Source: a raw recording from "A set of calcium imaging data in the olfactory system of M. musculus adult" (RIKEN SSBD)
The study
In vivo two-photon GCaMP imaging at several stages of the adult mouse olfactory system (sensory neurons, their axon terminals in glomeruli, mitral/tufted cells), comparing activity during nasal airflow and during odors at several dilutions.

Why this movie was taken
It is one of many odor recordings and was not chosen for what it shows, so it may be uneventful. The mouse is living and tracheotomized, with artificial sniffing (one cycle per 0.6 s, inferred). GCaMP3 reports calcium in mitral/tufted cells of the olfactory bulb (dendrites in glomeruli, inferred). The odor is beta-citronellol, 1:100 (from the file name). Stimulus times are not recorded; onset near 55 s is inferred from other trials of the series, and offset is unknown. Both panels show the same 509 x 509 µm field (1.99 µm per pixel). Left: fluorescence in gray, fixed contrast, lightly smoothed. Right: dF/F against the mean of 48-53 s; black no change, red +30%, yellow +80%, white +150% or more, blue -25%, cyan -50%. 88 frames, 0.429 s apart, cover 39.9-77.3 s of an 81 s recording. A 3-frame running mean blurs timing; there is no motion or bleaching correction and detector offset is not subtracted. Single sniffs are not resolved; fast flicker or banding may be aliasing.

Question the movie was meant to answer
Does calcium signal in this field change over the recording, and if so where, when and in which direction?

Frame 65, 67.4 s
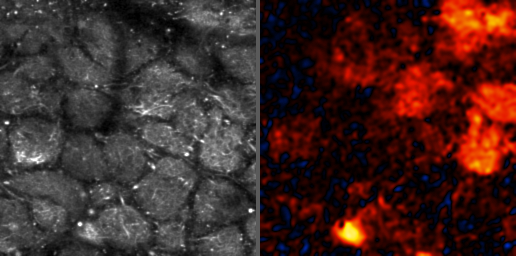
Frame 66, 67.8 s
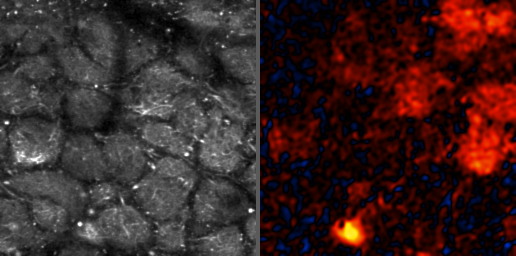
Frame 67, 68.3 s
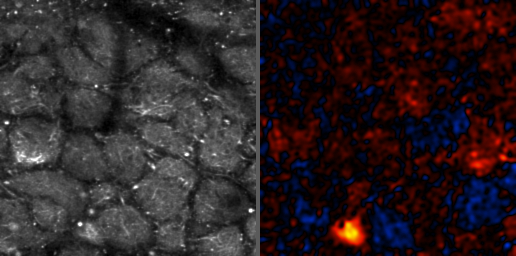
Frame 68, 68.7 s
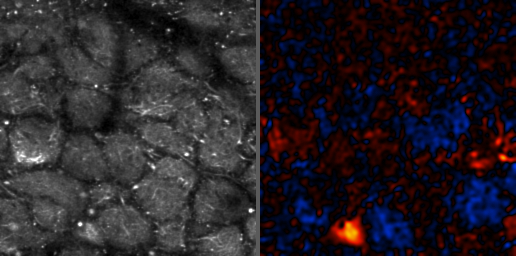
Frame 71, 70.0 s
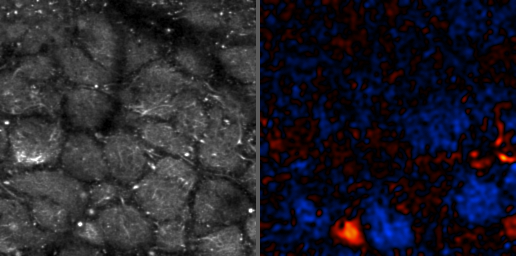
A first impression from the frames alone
A single process gains calcium as its glomerulus loses the odor response. Seen: from 68.3 s a curved process brightens to about +45% near 69.1-69.5 s while the tufts beside it fall to reference, and it is back at reference by 71.3-71.7 s. The notes report the same in two repeat trials. Established: some juxtaglomerular neurons, many at a glomerulus's border, fire at odor offset (PMC3578271). Inference: an offset-excited neuron whose process hugs a strongly driven glomerulus, perhaps released from inhibition or rebounding. Slow clearance would leave a falling signal, not a rising one.

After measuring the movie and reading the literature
A nerve fibre lights up as odor response ends
In a mouse's smell center, one thin nerve-cell process beside a strongly odor-driven cluster brightens for two to three seconds just as the odor response fades, in 3 of 3 trials of one odor, having shown no rise of that size late in the odor period.

What could not be tested comes first: odor duration was never varied, valve times are missing, and there are no blank trials or cell labels. The process rises 12.67-12.83 s after odor onset and 0.57-0.65 s after the glomerular half-fall; both intervals are equally constant, so timing alone cannot show that it follows odor offset.

What is seen is firm. As the odor response fades, glomerular tufts return to their pre-odor level, but one thin process on the right edge of a strongly driven glomerulus brightens. It has a shaft, a triangular swelling and a hooked piece leaving the field, and is visible in plain fluorescence. It does so in 3 of 3 trials, in one field and one odor, probably one mouse. In the main trial the hook climbs from 36% to 131% while the glomerulus centre falls to about 6%. Registered rises are four to five times the largest pre-odor excursion. The process shape at offset scores above every displaced position tried.

Motion and display do not explain it: shifts are subpixel and nearby bright spots do not brighten. The hook is the only place rising above 30% in all three trials at offset; of six pre-odor windows, one gave two such spots. At weaker thresholds pre-odor windows give more spots, so only the strong hook is distinctive. The 3-frame mean can stretch the event, not create it.

Late in the odor the hook shows no response of offset size; an injected one would have been detected. A smaller or early response is not excluded. The shaft hints at suppression, the hook does not. The pieces move together after odor (0.96-0.99) but weakly before, so a single cell is likely, not proven. Second bouts occur in 2 of 3 trials.

The observation stands, slightly earlier and larger than first described. The interpretation is partly supported: an OFF-responding neuron is most likely, with release from inhibition or rebound as one possible mechanism.

The nearest known result is PMC3578271: 3% of odor-responding juxtaglomerular cells respond at offset, following odor duration, and 4 of 7 odor-inhibited cells rebound. Some mitral/tufted cells respond to falling concentration (PMC6397952), and some superficial tufted cells can rebound in slices (PMC6620393). What remains new is the setting: one process in a presumed mitral/tufted-labeled mouse, moving opposite to the tuft it borders. The source paper could not be read. I score it as a clean new example of a known response type.

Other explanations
1. Late response at a fixed delay from odor onset. For: onset-to-rise is 12.67-12.83 s, as constant as fall-to-rise. Against: only the prior that OFF cells in PMC3578271 followed offset when duration was varied. About 12%.
2. Valve, airflow or sniff change, or input from elsewhere (another glomerulus, feedback), at odor end. For: no stimulus or breathing trace. Against: artificial sniffing in a tracheotomized mouse (itself inferred), and no second structure rises as strongly in all three trials. About 15%, overlapping the main explanation.
3. Ongoing bursting unmasked or reset when odor ends. For: second bouts in 2 of 3 trials and small pre-odor fluctuations. Against as chance: all 3 peaks fall within 1.3 s and the rise is about four to five times the largest pre-odor one. It may be part of the mechanism; chance timing below 2%.
4. Motion, focus or display subtraction. Against: raw gray brightening, flat bright spots, slow shifts below 0.5 px, survival after registration. About 2%.
5. Slow clearance or fading scattered light. Against: absolute F rises from a trough. About 1% for the process; likely for the remnants at (214,153) and (220,165), which only decay.
6. Glial or vessel signal. Against: presumed neuronal label and neurite form; not tested. About 3%.
7. Two cells rather than one. For: weak pre-odor coupling of the pieces and the gap between them. Against: post-odor correlation 0.96-0.99, though shared offset drive could also give that. About 20%; it changes the anatomy, not the response.

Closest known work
Nearest: PMC3578271 (opened, passages), in vivo two-photon imaging of mouse juxtaglomerular neurons. 3% of responding cells and 2% of responding glomerular regions had OFF signals, OFF latency followed odor duration, and 4 of 7 odor-inhibited neurons rebounded at offset. Same: calcium rise at offset close to a glomerulus. Differs: bulk dyes and cell bodies. What is left as new is only the setting: one process in a presumed mitral/tufted-labeled mouse, opposite in sign to the tuft it borders, in 3 trials.
PMC6397952 (opened, passages): a subset of mouse mitral/tufted cells respond to concentration decrements. Same: OFF-like output neurons. Differs: spiking, no dendritic imaging.
PMC6620393 (opened, passages): rat slices; vasopressin superficial tufted cells are mainly inhibited by olfactory nerve stimulation and 9 of 23 spike on rebound from injected current; external tufted cells rebound-burst. Mechanism precedent only; no odor.
PMC3610170 (opened, passages): offset responses in awake mitral/tufted imaging can come from sniff bursts.
PMC8059884 (opened, passages): mitral/tufted suppression mirrors reduced glutamate; no offset-excited process in the passages read.
PMC4219419 and PMC11908152 (opened): no match for offset or rebound terms.

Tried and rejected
Rejected as the cause: drift and focus, saturation, display subtraction, slow clearance, chance bursting. Field-wide brightening at offset: not seen. Hidden ON response: an offset-sized one late in odor is excluded for the hook by template and injection tests; a smaller or early one is not. The injection test is weaker on the shaft (injected weight only 0.40-0.55). Suppression during odor: suggested on the shaft, absent on the hook, so not claimed. Offset versus fixed delay by timing: could not be separated. A second faint process at (180-192, 155-163) appeared in the unregistered rise map, but its ROI only decayed. A source-paper search failed.
Processing: the 3-frame mean smears timing by about one frame and lengthens the event but cannot create a rise; light smoothing and 8-bit gamma display alter amplitudes, and percentages are from re-linearized display values without offset subtraction, so they are approximate. The excerpt (39.9-77.3 s) does not reach the end of the recording. A single optical plane leaves the gap and the missing soma unresolved.

